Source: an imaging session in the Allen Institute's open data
# Where the eye points helps decide which somatostatin cells answer a picture

A head-fixed mouse watches one photograph flash again and again. In its visual cortex an inhibitory neuron answers each of the first eight flashes. Then the mouse starts to walk and its eye jumps sideways. That neuron falls silent and a second takes over. Three flashes later the eye jumps partway back, and a third neuron replaces the second. The photograph has not changed.

This hand-over is the most striking feature of one session recorded from 34 somatostatin (Sst) interneurons in primary visual cortex. Sst cells are often described as broad poolers of local activity, and these had much in common. Most ignored the same two pictures, most responded far more strongly during running, and most nearly shut down when the mouse finally went quiet. Within that common envelope, however, a cell's response depended on where the eye pointed. The picture and the animal's state largely set how much Sst activity there was, and gaze helped decide which cells supplied it.

## The circuit and the experiment

Other work has established the outline of this circuit. Sst cells collect excitation from pyramidal neurons and return inhibition to their dendrites. They tend to prefer large stimuli and have been proposed to let the surroundings of a stimulus suppress the response to its centre. They inhibit, and are inhibited by, interneurons that express vasoactive intestinal peptide (VIP). In the task used here, familiar pictures suppress VIP cells, which ramp up in the gaps between flashes (Garrett et al., 2020, eLife). Only Sst cells were recorded here, so statements about their inputs are inferences.

The session comes from the Allen Institute's Visual Behavior project. A four-month-old male mouse expressed the calcium indicator GCaMP6f in Sst cells. Three planes, listed at depths of 75, 154 and 225 µm, held 16, 10 and 8 cells and were imaged about 11 times a second. For an hour, one of eight natural pictures flashed for 250 ms every 750 ms, and the mouse earned water by licking when the picture changed. On 184 occasions a flash was omitted. Five minutes of grey screen came before and after the task, and a repeated film ended the session.

The pictures were familiar from 12 earlier sessions. The mouse worked in bouts and reported 62 of 264 changes, with a median delay of 0.45 s. It hit 15 of 20 in the first 12 minutes, when it also often licked without cause, and none after minute 43.

Flashes excited 27 of the 34 cells and suppressed four. Three had no consistent average response. In the excited cells, calcium reached half its peak about 0.14 s after picture onset and peaked at 0.28 s. Below, a "response" is this rise above the level just before the flash, and "the population" means these 27 cells. Ranges in brackets are 95% intervals.

## 1. Saccades change which cells respond

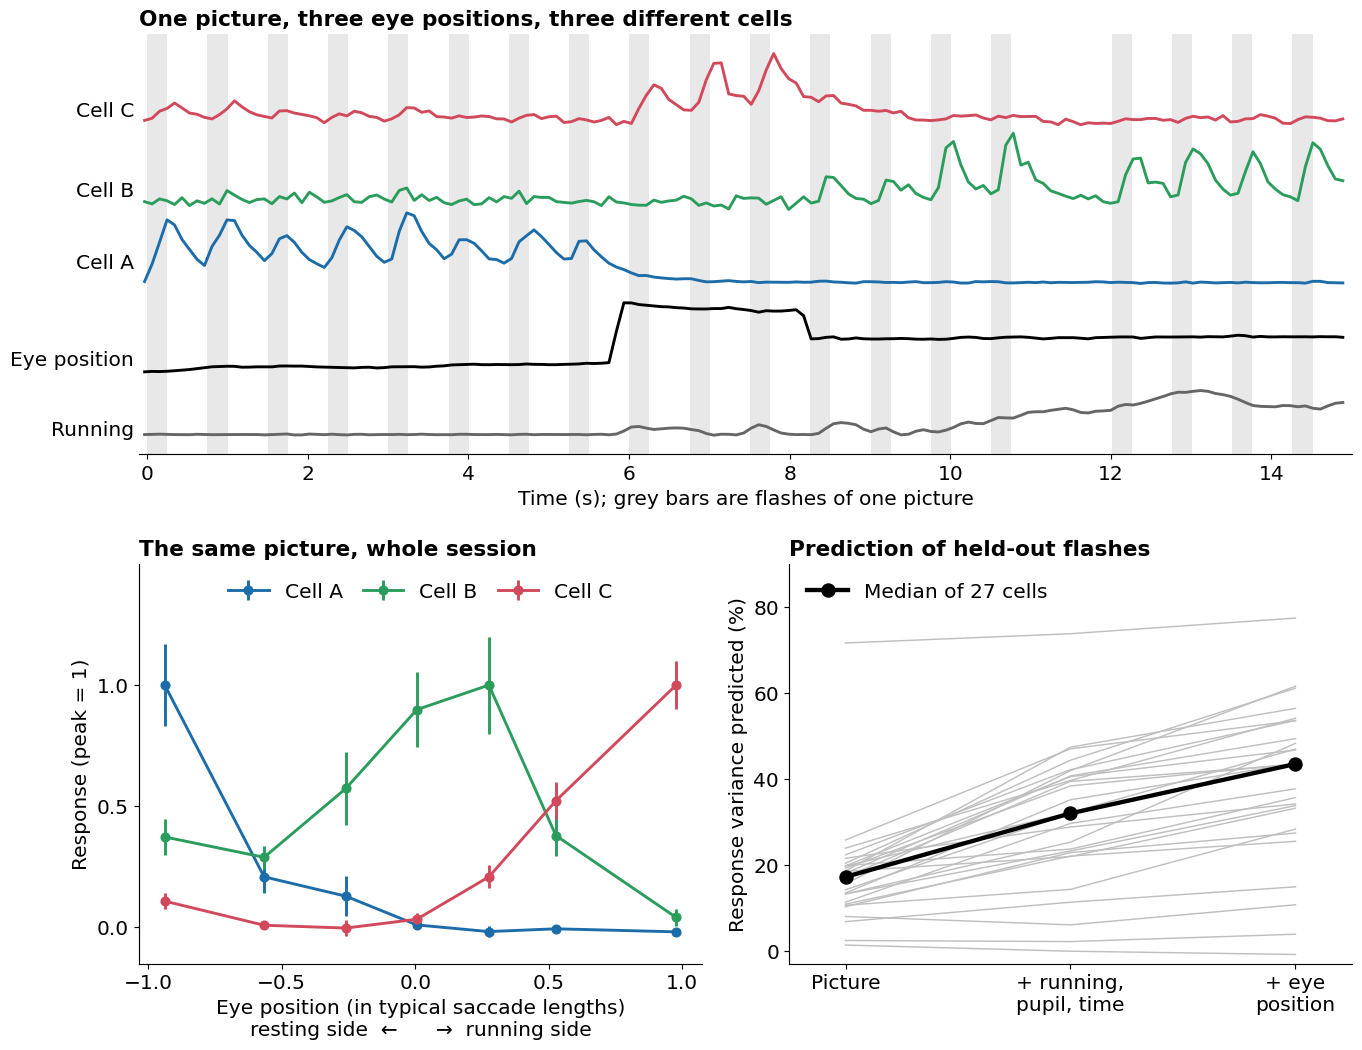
The mouse made 620 horizontal saccades, or rapid eye jumps, during the task. A typical one shifted gaze by about 7% of the eye's width. Gaze was tied to locomotion. In 72 of 81 starts of running, the eye jumped in one particular direction within a second of the start, against 21% of randomly chosen moments. It usually jumped back when the mouse stopped. I call the two directions the running side and the resting side.

The top panel shows the opening episode, chosen for its clarity. Across the whole session the same three cells kept their preferred eye positions for that picture (lower left). Cell A needed one picture and one extreme of gaze, and answered too rarely to count among the 27 excited cells.

Dependence on gaze was the rule. In the median excited cell, picture identity predicted 17% of the variance in responses to held-out flashes. Adding running, pupil size and time in the session raised this to 32%, and adding eye position raised it to 43%. In 26 of 27 cells the real eye record did better than all of 100 time-shifted copies.

Gaze changed what the cells preferred. Eighteen of 27 had a different best picture on the two sides of the gaze range. When separate halves of the data were compared, the best picture differed 68% of the time between opposite eye positions and 33% of the time at the same position. Letting gaze simply scale all of a cell's responses up or down predicted only 34% of the variance. Gaze could also change the total: during running, the population response to two of the effective pictures fell to about a third when the eye lay far to the running side.

The switch was immediate. The pattern of responses across cells correlated at 0.41 between successive flashes of a picture when the eye held still, but at only 0.15 when a saccade intervened. Running does not explain this. In 160 such pairs of flashes the eye jumped while speed barely changed, and gaze still predicted which cells would rise and which would fall (correlation 0.44, against −0.03 without gaze). The effect also survived allowing for brain movement, licking and stray light from surrounding fibres. It was much weaker when the mouse stood still and responses were small: gaze then raised the prediction from 16% to 19%, compared with 39% to 49% during running.

The probable mechanism is ordinary vision. A saccade slides a new piece of the photograph onto each cell's receptive field, the region of space that drives it. Receptive fields were not mapped, so an internal signal of eye position cannot be excluded. Either way, these cells do not all report one local average. Saccades in head-fixed mice average 6 to 7 degrees (King et al., 2023, eNeuro). If this mouse's uncalibrated saccades were similar, Sst cells register fairly small shifts.

## 2. Two of the eight pictures barely engage the population

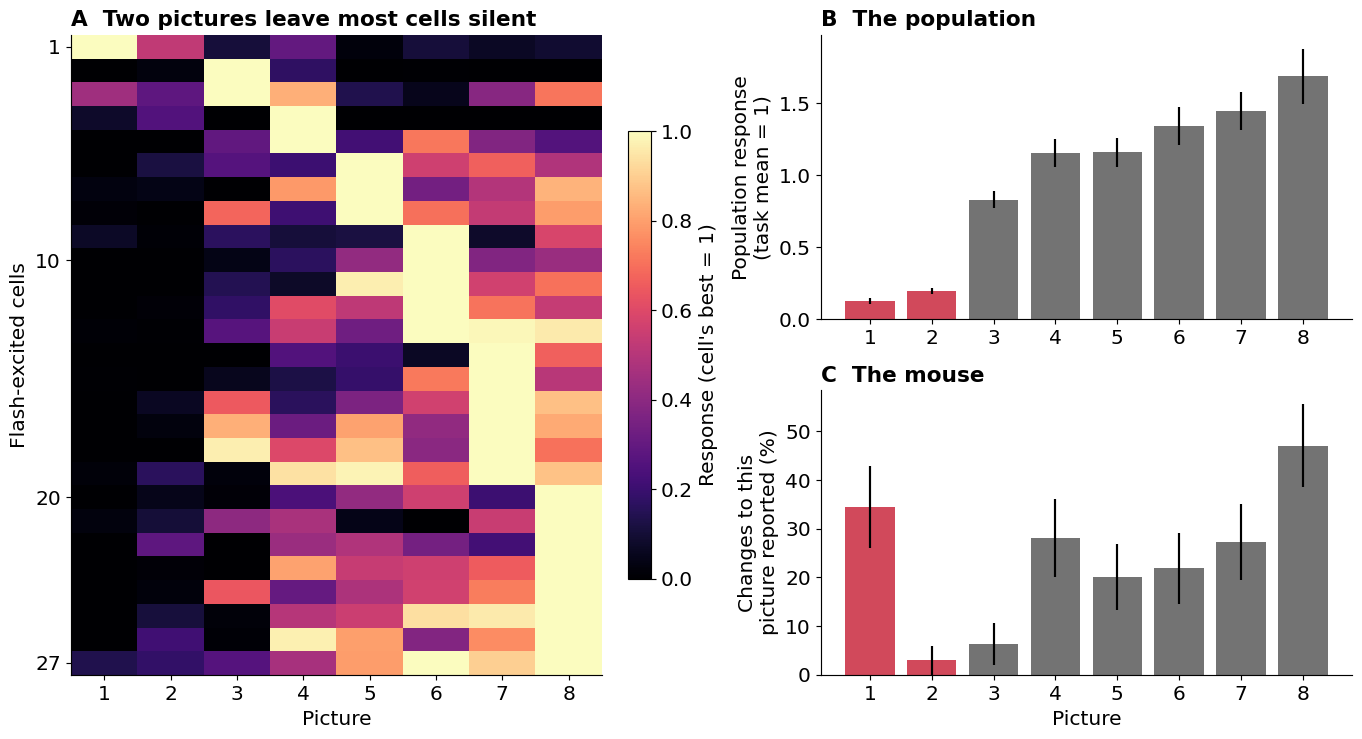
The cells differed in their favourite pictures but agreed on which to ignore. Pictures 1 and 2, numbered here by the response they evoked, drove the population only 12% as strongly as the other six. In 23 of 27 cells the response to this pair was less than a quarter of the response to the rest. The gap held on both sides of the gaze range and during running. It also appeared in the surrounding labelled fibres, so it extends beyond the sampled cells. Only one cell preferred either picture.

The mouse could still detect a change to picture 1. It reported 11 of 32, its second-best score, but only 1 of 34 changes to picture 2. Across the eight pictures, Sst drive and detection were not reliably related (rank correlation 0.36, p = 0.39), although the other seven did follow a rising trend. A strong Sst response to the new picture, in this patch of cortex, was evidently not needed to notice a change.

Sst cells are known to favour strong stimuli, with contrast tuning complementary to that of VIP cells (Millman et al., 2020, eLife). My guess is that these two pictures offer little contrast in the part of the visual field that this patch serves. The pictures themselves were not available to check.

## 3. Running amplifies the cells, while their responses at rest fade over the hour

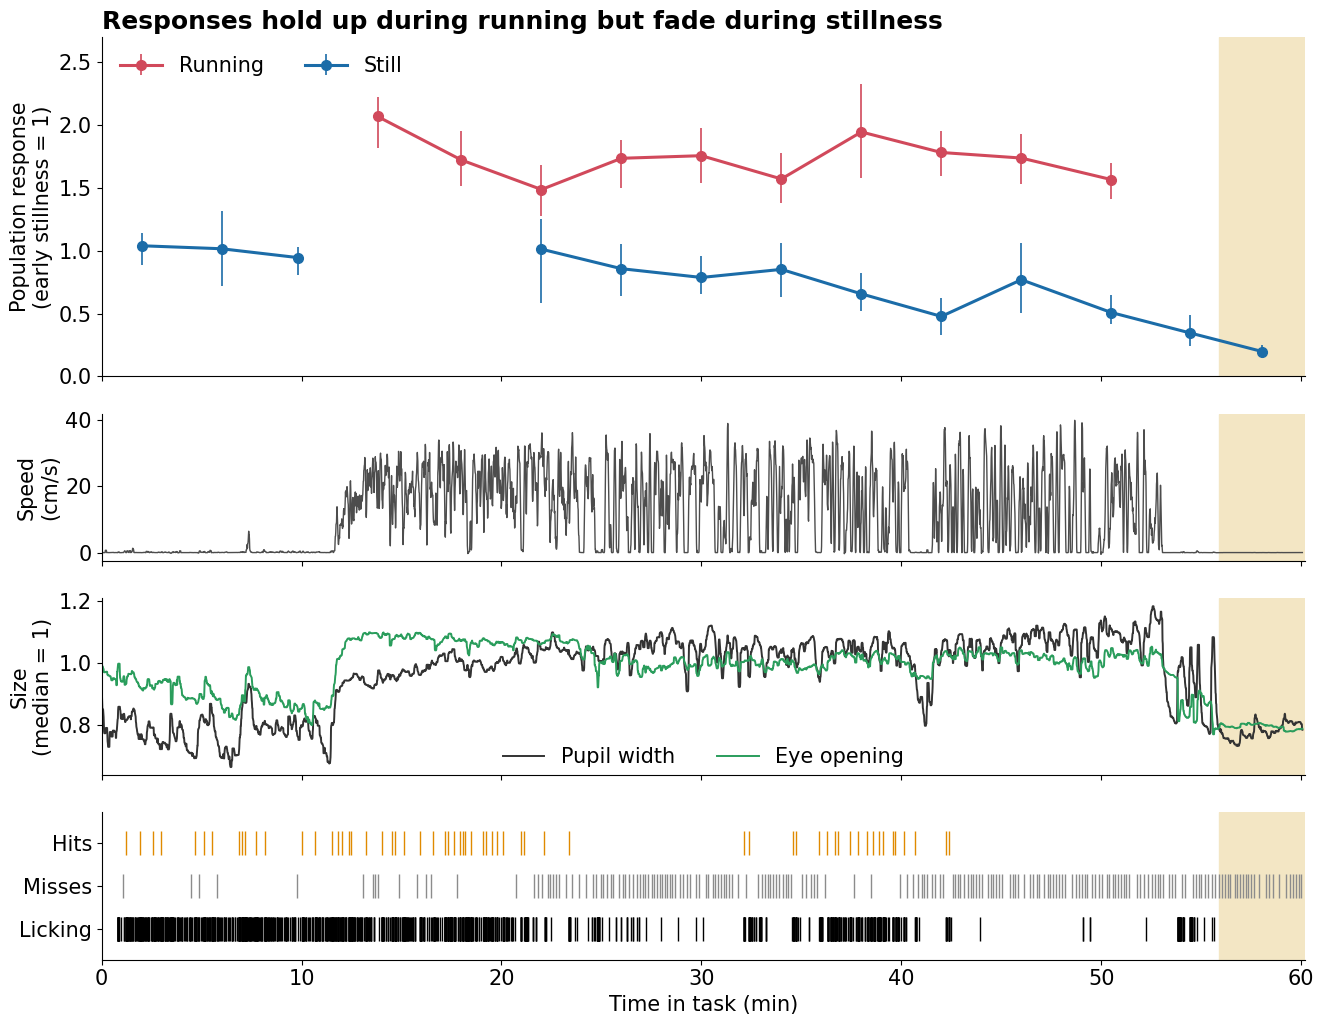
Running moved the eye, but gaze does not explain its effect. With picture and eye position matched, the population response was 2.7 times larger during running than during the pauses between runs (2.2 to 3.6). All 27 cells shifted in that direction, and matching pupil size as well left the ratio unchanged. Against the first 12 minutes, when the mouse stood still but licked eagerly, the gain was only about 1.7.

Running acted on the visual response and added almost nothing by itself. On the steady grey screen it raised the median cell's signal by 0.03 times the recording noise, compared with 1.2 times during flashes. Willingness to do the task made no difference while the mouse ran: responses in bouts of work were 99% of those in stretches without a hit.

This agrees with reports that locomotion boosts Sst responses to large stimuli, contrary to the simple scheme in which running recruits VIP cells that shut Sst cells off (Dipoppa et al., 2018, Neuron). That study also found a rise on a grey screen, which was scarcely present here. Stronger visually driven excitation during running is the likely cause.

The surprise is that stillness was not one state. Allowing for picture and gaze, responses at rest slid to 83% of their early level in pauses up to minute 40, to 57% in later pauses, and to 35% just after the last run at minute 53. In the final four minutes (shaded) the mouse neither licked nor made more than a rare saccade, and its median pupil width was back within 1% of the early value. Yet the response was only 18% of the early one (13 to 27%), and it fell in 26 of 27 cells. Leaving out early flashes near licks gave 22%.

A fading recording is an unlikely explanation. Responses during running after minute 40 were 96% of those before, and resting fluorescence dropped by only about 8% over the hour. Minutes later, with the mouse running again, the cells responded strongly and reliably to the film. The eye opening was 12% smaller in the final spell than in the first, so the mouse may have been drowsy, and a lowered lid may have contributed. I suspect a gradual withdrawal of neuromodulatory drive such as acetylcholine, which running restores. Whatever the cause, two spells that looked identical in speed and pupil size differed fivefold in Sst response.

## 4. Similarly tuned cells fluctuate together

Responses to the same picture rose and fell together across cells, with a mean pairwise correlation of 0.22, against zero for time-shifted records. Running, pupil, time and gaze together accounted for about half of this shared variance, leaving a correlation of 0.16. Gaze contributed little to that reduction.

The remaining coupling was graded. It was stronger between cells that liked the same pictures (rank correlation 0.65) and in cells with larger responses. The 16 most coupled cells, a core drawn from all three planes, correlated with each other at 0.32 on average. Five others were almost independent, including one with exceptionally large, clean responses to a single picture. Coupling was about as strong between planes as within them and depended little on distance. It was 0.13 even after deliberately over-subtracting stray light.

The shared fluctuation was brief, with a correlation of 0.31 from one flash to the next. It was also nearly absent during the two weak pictures (0.03, against 0.17 for the others), when recording noise makes up more of the signal. A common pool of pyramidal inputs, whose response varies from flash to flash, would produce this pattern.

## 5. The population response to a change outlasts the decision

A pure change detector would single out the first flash of a new picture. This population stayed raised for four. Compared with the sixth and later flashes, and allowing for picture, gaze and state, the first flash evoked 16% more (5 to 29%) and the second to fourth 27% more (16 to 37%). Their order is uncertain: firing inferred from the calcium was about equally raised on both, and the surrounding fibres favoured the first flash. By each measure, Sst activity stayed raised for about two seconds after the mouse would normally have licked. The rise was still 20% after missed changes, so it did not require reward.

The average hid two opposite behaviours. Four cells responded 1.4 to 2.7 times more to the first flash than to the next three, and all four lay outside the core. Five cells, four of them in the core, began at only 0.3 to 0.7 of their later response. These tendencies repeated across separate halves of the changes (correlation 0.88).

The decline after the fourth flash probably reflects adaptation to the repeated picture. Excitatory synapses onto Sst cells are known to strengthen with repeated use, which could contribute to the build-up in some cells, although 750 ms is a long gap for that process to bridge. Transient inhibition from VIP cells at the change is another candidate. The early-responding cells may be a different subtype.

Evidence for a signal preceding the lick was inconclusive. The response to a change was 22% larger on hits than on misses (6 to 40%). The difference was about 50% in inferred firing, but 11%, indistinguishable from zero, with another allowance for leftover calcium. Flashes just before a hit, or triggering a premature lick, did not stand out. The fastest licks began during the response, so alertness or movement could explain the difference.

## 6. One suppressed cell signals saccades, unless a picture interrupts

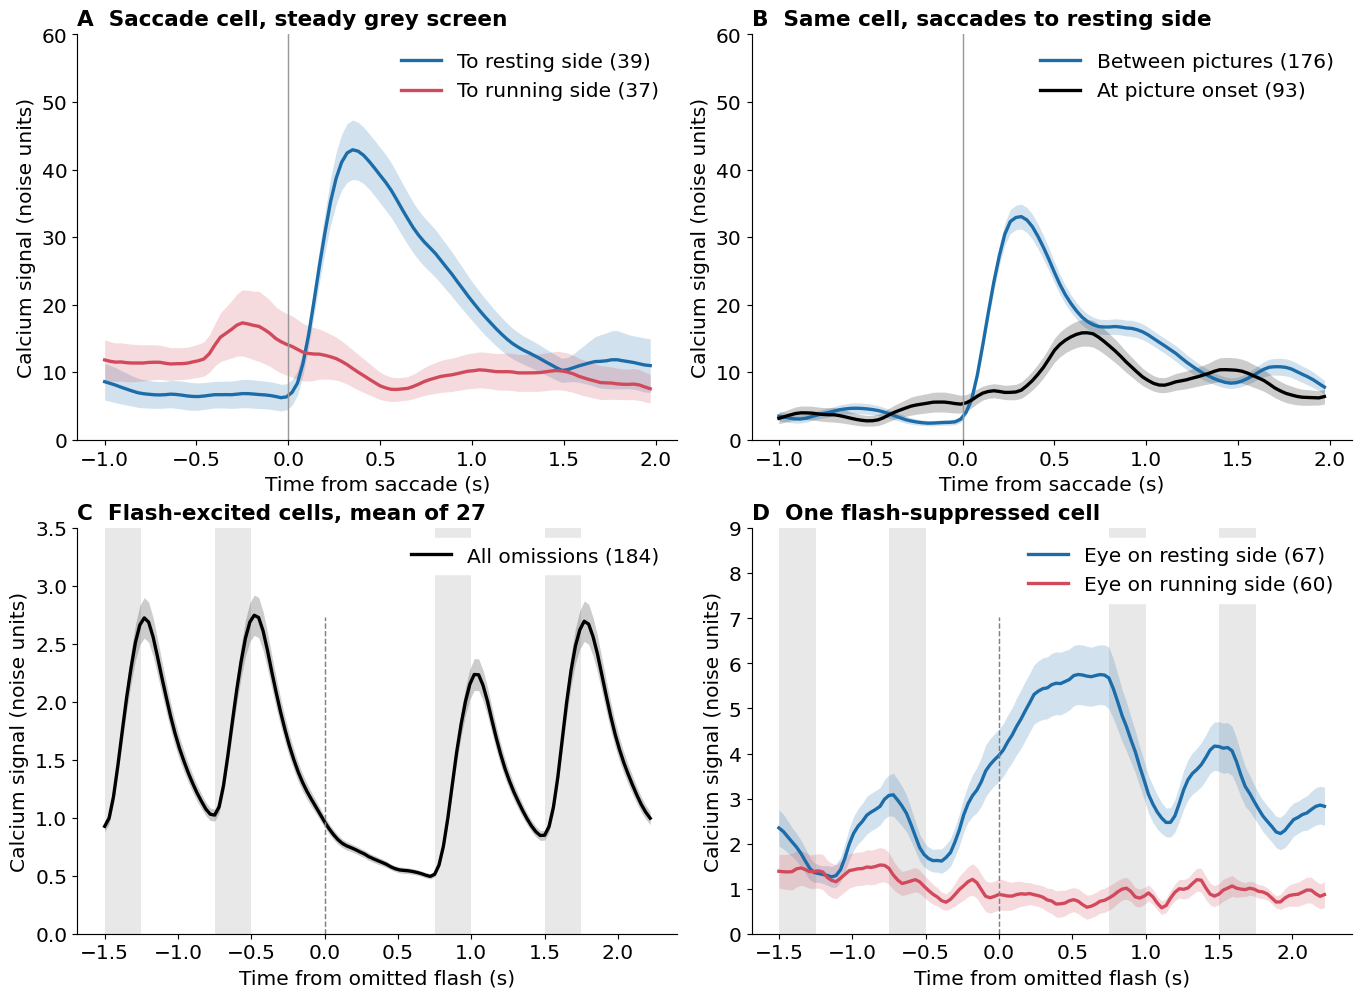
One of the four flash-suppressed cells was strongly driven by eye movements (panels A and B; the numbers in the keys count events). On the steady grey screen it gave a large transient after 36 of 39 saccades to the resting side, and after only 2 of 37 in the other direction. Its calcium rose after the eye moved, reaching half its peak at 0.15 s. Half of its large transients followed such a saccade, where chance would give 6%. Movement of the brain is an unlikely source. This cell's fluorescence more than doubled, while that of the median cell in the same plane changed by less than 1%.

Pictures blocked the signal. When the saccade fell within 125 ms of a picture's onset, the prompt response was only 13% of that to equally large saccades between pictures. A smaller, delayed rise followed once the picture had gone.

Visual cortex receives a direction-specific, non-visual saccade signal from the pulvinar nucleus of the thalamus (Miura and Scanziani, 2022, Nature). This cell could be a target of that pathway. In a large survey, 22% of Sst cells were excited or suppressed around saccades, the highest share of any labelled line (King et al., 2023). However, this cell also fired at fixed moments of the film and did not anticipate the saccade. It may simply detect motion, such as the edge of the screen sweeping across the retina. In either case, some picture-driven inhibition or loss of excitation can override its strongest input in the task.

## 7. An apparent response to a missing picture depends on gaze

When a flash was omitted, none of the 27 excited cells responded. Their calcium kept decaying (panel C). Two suppressed cells did the opposite and climbed until the next picture arrived, much as VIP cells are known to do. The climb needed no saccade.

It is tempting to read this as a signal of violated expectation, but one of the two cells argues otherwise (panel D). It climbed by 2.0 noise units when the eye lay on the resting side and not at all (−0.2) when the eye lay on the running side, although the mouse was then nearly always running too. Its climb began before the picture was due and did not steepen afterwards. It showed the same preference on steady grey, when no picture was expected. There its signal was 3.6 noise units with the eye on one side and 0.6 on the other, and the preference held whether the mouse ran or stood still.

This cell probably responds to something that is there when the picture is absent, perhaps the border of the grey screen, and each picture interrupts that response. An omission would merely lengthen the time available. The second cell also depended on gaze, preferring a central position. Its climb did steepen after the omission, so a timing signal remains possible in that case.

## What this suggests about Sst inhibition

In this mouse, Sst activity was governed at two levels. Picture content and behavioural state moved most cells together, over a roughly eightfold range each. Eye position then helped distribute the activity among individual cells, and shifted about ten times a minute. If different Sst cells contact different dendrites, a saccade would move inhibition from one set of dendrites to another. That consequence is a guess, since inhibition itself was not measured.

These are 34 cells from one animal that moved its eyes often, and the last two findings rest on three cells. The genetic line also labels some fast-spiking interneurons (Hu et al., 2013, Frontiers in Neural Circuits), so the unusual cells may not all be typical Sst neurons. The central result is broader, holding in 26 of 27 excited cells: part of what looks like unreliability in an Sst cell is a consistent response to a picture seen from a different eye position.

